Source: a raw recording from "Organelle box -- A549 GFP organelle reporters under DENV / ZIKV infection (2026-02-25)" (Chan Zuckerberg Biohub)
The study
Live A549 human lung adenocarcinoma cells, each well carrying one GFP-tagged organelle marker, are imaged in 3D every 6 h on a spinning-disk confocal in four conditions: dengue virus, Zika virus and two uninfected replicate wells.

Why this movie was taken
It is one of many fields collected to compare organelles with and without virus, not chosen for what it shows, and may be uneventful. This field is from dengue well C5. Left panel: GFP-tagged GOLGA2 (Golgi marker), the archive's maximum projection, which may not span the cells' whole depth; reduced in size, gamma 0.7, fixed contrast, brightest parts can saturate. Right panel: label-free phase, one plane, same field. Only a minority of cells on this plate appear to carry the tag. No channel reports which cells are infected. Only 4 frames, at 0, 6, 12 and 18 h after the first; filming began a few hours after virus was added (exact delay and dose not given). Cells can move, divide or detach unseen between frames. 0.352 µm per pixel. No correction for bleaching, drift or focus was added.

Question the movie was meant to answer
Do the distribution and brightness of the Golgi marker, and the cells' shape and number, change over 18 h in a dengue-exposed well, or stay the same?

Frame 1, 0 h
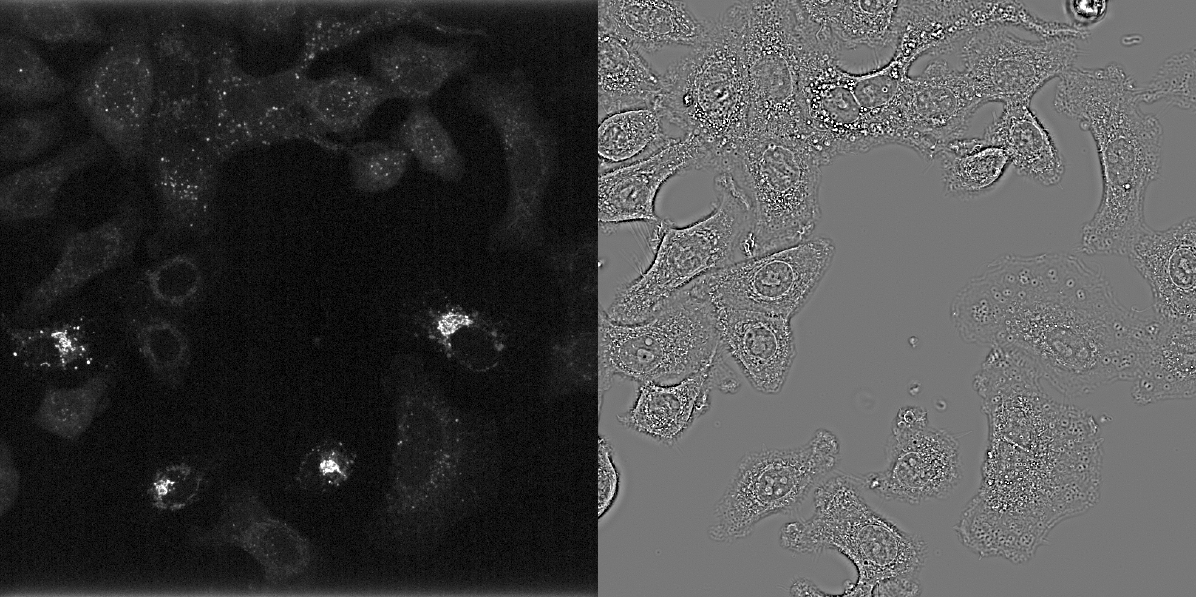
These are A549 lung epithelial cells, some carrying GFP-tagged GOLGA2 (GM130), a matrix protein on the cytoplasmic face of the cis-Golgi. There it helps tether vesicles arriving from the ER and link stacks into a ribbon, which dynein normally gathers along microtubules near the centrosome. In other work, dengue replicates on remodelled ER membranes and its new particles leave through the Golgi, where furin cleaves prM (PMC12670889); in infected Vero and BHK-21 cells, GM130 staining has become diffuse by 48 h (PMC8648732). The experiment asks whether that load, or the cell's response to it, alters the Golgi or the cells over 18 h.

Four cells clearly express the tag, and each keeps a Golgi gathered on one side of its nucleus. In the close-up, one forms a dense, convoluted mass capping the nucleus, with smaller elements trailing around the nuclear edge; another is a tight cluster ringed by puncta. These outliers may be ER-exit-site-associated elements, mini-stacks or an effect of overexpression; tagged cells in uninfected wells have them too, so they are not evidence of infection. The other cells show only haze and scattered specks, most distinct in the upper island, probably autofluorescent lysosomes or very weak expression.

By phase, most cells are flat and well attached, in islands with open space to move into. One cell in the upper island, and a thin process beside it, are packed with refractile vesicles, a possible early sign of stress or degeneration. A round refractile object at the upper edge could be a dividing or dying cell, or debris. Infection status is unknown, so none of this can be tied to virus.

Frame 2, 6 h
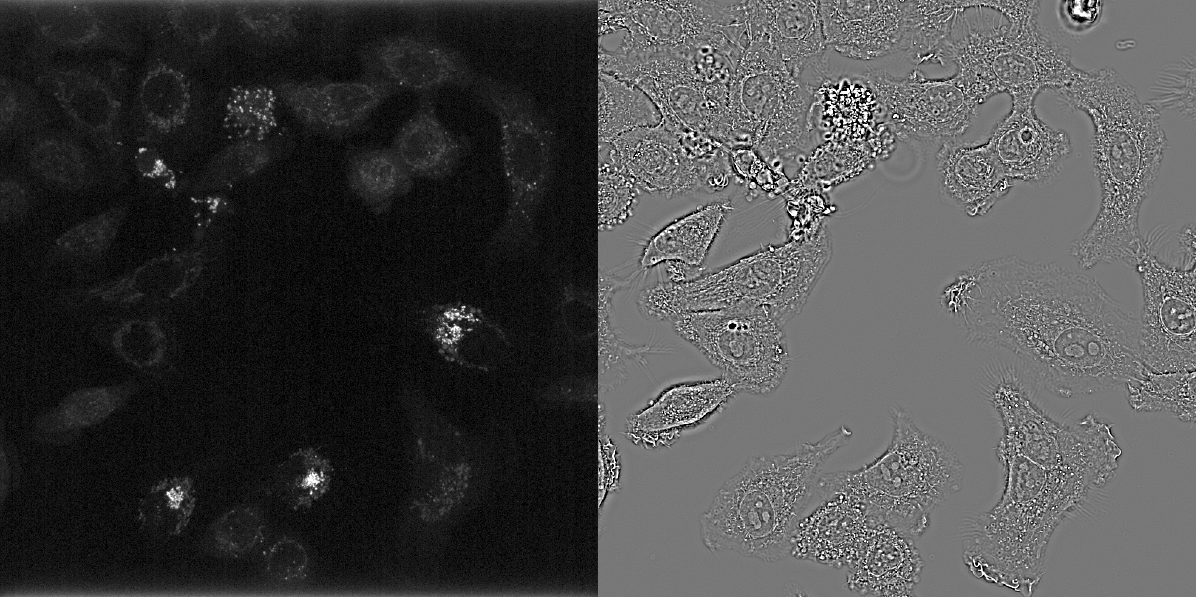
Some cells in the crowded upper island appear to be dying. The cell already packed with refractile vesicles has probably contracted into the coarsely granular ball now in its place. Two shrunken, irregular bodies lie beside it, where a flat, speckled cell stood at 0 h, so they are probably what remains of that cell and perhaps a neighbour. All three carry bright puncta. Neither earlier cell had a dense tagged Golgi, so the puncta are more likely autofluorescent lysosomes or residual bodies drawn together by shrinkage than GOLGA2 on a disassembling Golgi, though weak expression is not excluded. At the bottom, two touching neighbours have also turned coarsely granular.

The tagged cell at the left has left its place. A thin cell margin trailing retraction fibres now lies at that edge of the field, so it most likely crawled out of view rather than died.

Three tagged cells remain and keep a juxtanuclear Golgi, so microtubule-based positioning seems to hold. Only the central cell's Golgi has clearly begun to loosen: its dense mass has parted into two granular clusters along the nucleus, while the lower pair keep cores as compact as before. Cell-cycle stage or focus could contribute. The round object at the upper edge has not changed, making mitosis unlikely.

Other cells have spread, moved or retracted, leaving fine fibres. In other work, A549 cells infected with dengue at high dose looked no different from mock cells at 28 h (PMC3966871), so this early death cannot be assigned to infection.

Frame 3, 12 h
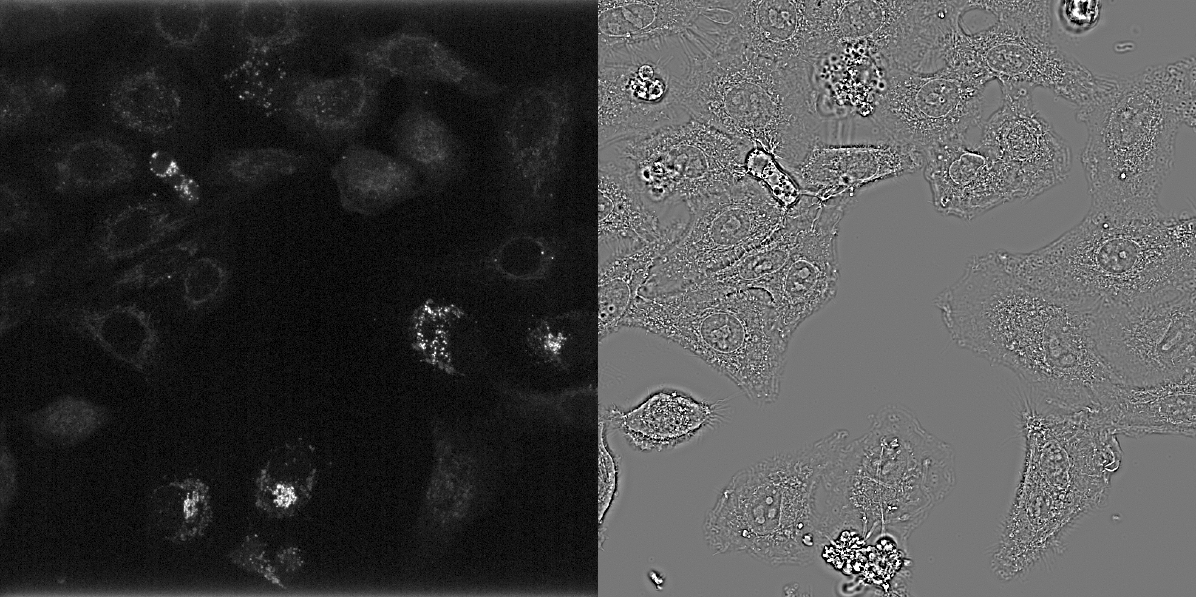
The Golgi is coming apart in one tagged cell but not in its tagged neighbours. In the central cell, the two dense GOLGA2 clusters seen at 6 h have opened into separate puncta around a hollow, still on one side of the nucleus; the marker's spread about its centre has grown from about 5 to 7 µm and the number of separate pieces has roughly doubled. Links between stacks have probably loosened while microtubule-based positioning persists. The cell is still flat with visible nucleoli, so it is not in mitosis. Late-G2 unlinking, which mitotic entry requires (PMC9263219), stress or infection could each do this. The two lower tagged cells keep compact cores, and so does a fourth at the right edge, a large flat cell that is probably a migrant. The well therefore shows no uniform Golgi response.

Death continues: at the bottom, both granular neighbours have collapsed into adjoining masses of refractile vesicles, still tethered by thin strands to the living tagged cell above. Puncta now glow there, where the cells had shown only faint signal, so puncta in dying bodies may be largely autofluorescence. In the upper island, one shrunken body is gone or has merged with the other, which has lengthened into a smooth-edged, two-lobed rod, and the granular ball's puncta have lost more than half their signal.

Surviving cells still spread and make contacts, especially at the right, so motility and adhesion persist.

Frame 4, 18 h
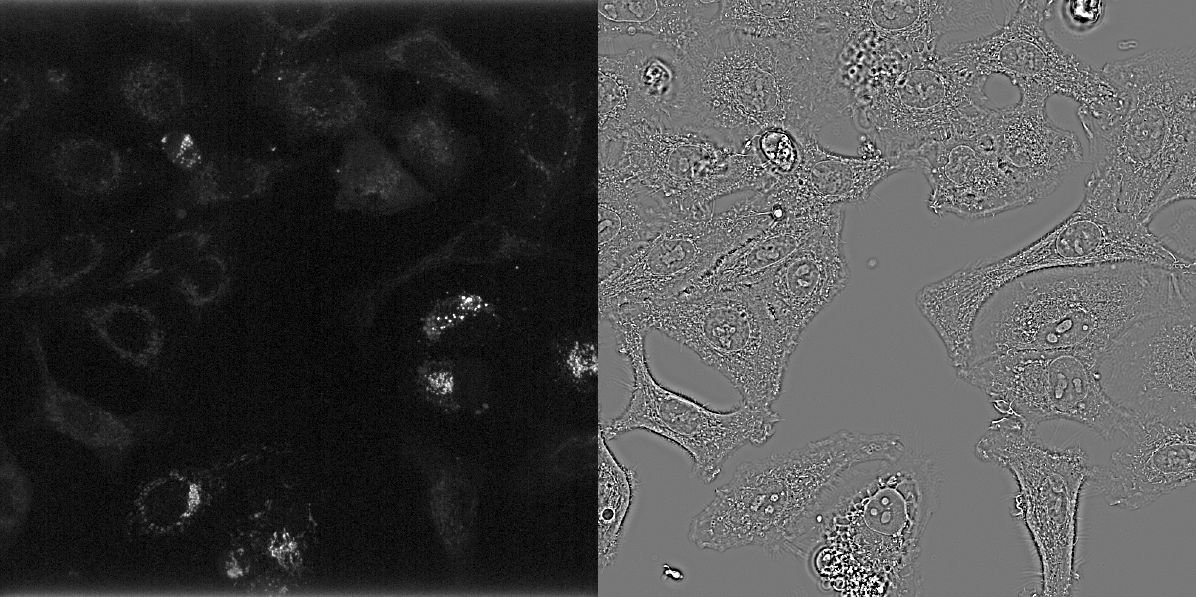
The Golgi is being reorganised in individual cells, without any well-wide collapse. Where one loosened GOLGA2 array sat at 12 h, two adjacent tagged cells now lie, one with a crescent of separate bright puncta and dimmer round bodies, the other with a compact granular cluster. Division is the better reading: the two flat cells meet along a straight seam in the earlier cell's place, and both carry dim round bodies like those it had. The large flat tagged cell at the right edge appears to be the one seen at 12 h, shifted outward, so it is unlikely to be the source of the second cell. Mitosis was not seen, and another tagged migrant remains possible. In an uninfected well, tagged cells likewise went from scattered Golgi elements to compact ones within 6 h around division, so this sequence needs no virus.

In the lower pair, one cell keeps a dense cap but has elements ringing its nucleus and others strung along a process for some 30-40 µm, and the other's core has opened into clumps and short strands. Both Golgi remain juxtanuclear, so microtubule anchoring probably holds.

The second cell's clear nucleus and nucleoli suggest it is alive. The refractile vesicles beside it are probably its dead neighbours, perhaps being engulfed, and a separate bright cluster lies in a rounded refractile body there, so it is probably not part of the living cell's Golgi. In the upper island, the granular ball has flattened and lost most of its puncta, and the rod-like body has rounded up and dimmed. The spindle-shaped cell at the left has spread and joined its neighbours. Without infection labels, none of this can be attributed to dengue in any given cell.

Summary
GOLGA2 on the cis-Golgi helps capture ER-derived vesicles and link stacks into a ribbon, while dynein normally gathers that ribbon beside the nucleus. At 0 h, four clearly tagged A549 cells held dense juxtanuclear Golgi with scattered outlying elements, and one untagged cell was already packed with vesicles. At 6 h, three tagged cells were recognisable; the central cell's Golgi had begun to part, the lower pair's had not. The left tagged cell had probably crawled out of view, and cells in the upper island had contracted or broken up. At 12 h, the central cell's Golgi had opened into separate puncta, while the lower pair kept compact cores, another tagged cell appeared at the right edge, and two bottom cells had collapsed. At 18 h, two tagged cells occupied the central cell's place, one with dispersed and one with clustered Golgi. In the lower pair, one cell kept a dense cap plus a ring of perinuclear elements, and the other's core had loosened. Cell death was local, and many survivors kept moving, spreading and making contacts.

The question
The Golgi marker's distribution changed in individual cells, but without a well-wide response. The clearest evidence is the central cell, whose marker spread grew from about 4 to 7 µm between 0 and 12 h, and the lower pair (12 to 18 h). GOLGA2 brightness showed no consistent trend; saturation, focus, bleaching and few tagged cells prevent firm measurement. Some cells contracted or fragmented by 6 and 12 h, yet the field was not depleted: cell cover rose from roughly 65% to 78%. Net number is uncertain because cells could divide or migrate unseen. Three uninfected fields from two wells also show outlying Golgi elements and scattering around division, so the Golgi changes here are not specific. Collapsed, vesicle-filled bodies are different: they recur in two other fields of this dengue well, and I found none as marked in those uninfected fields. That hints at a link with virus, but fields of one well are not independent and infection is unlabelled. The movie shows that change occurred, not that dengue caused it. The diffuse GM130 seen at 48 h of dengue infection in Vero and BHK-21 cells (PMC8648732) is not seen by 18 h.

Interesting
1. Living cells may be engulfing dead neighbours. At 12 and 18 h, refractile vesicles lie against or within flat cells, notably beside the lower cell's intact nucleus. Airway epithelial cells can ingest apoptotic cells (PMC7448217). Moderately likely, but one phase plane cannot separate inside from beneath. Test with a membrane dye, a pH-sensitive label on dying cells and 3D imaging.

2. Fluorescence in dying bodies has different fates, and probably is not GOLGA2. The granular ball's puncta lose more than half their summed signal by 12 h and about 90% by 18 h, while the compact body in the upper island keeps bright puncta and loses about a third, only after 12 h. These bodies, like those at the bottom, seem to come from cells with no dense tagged Golgi, which favours autofluorescent material leaking or being degraded at different rates. Low to moderate confidence. Test with spectral imaging, untagged controls, and GOLGA2 and cleaved-caspase staining.

3. Golgi dispersal in the central cell precedes two adjacent tagged cells with unlike Golgi. Late-G2 unlinking, then division and uneven reassembly, fits best, because the pair share a straight seam and similar dim bodies and the right-edge cell appears to have stayed in place. It is unproven, since a migrant could have arrived unseen. Test with imaging every 10 minutes, a cell-cycle reporter and end-point NS3 or E staining.

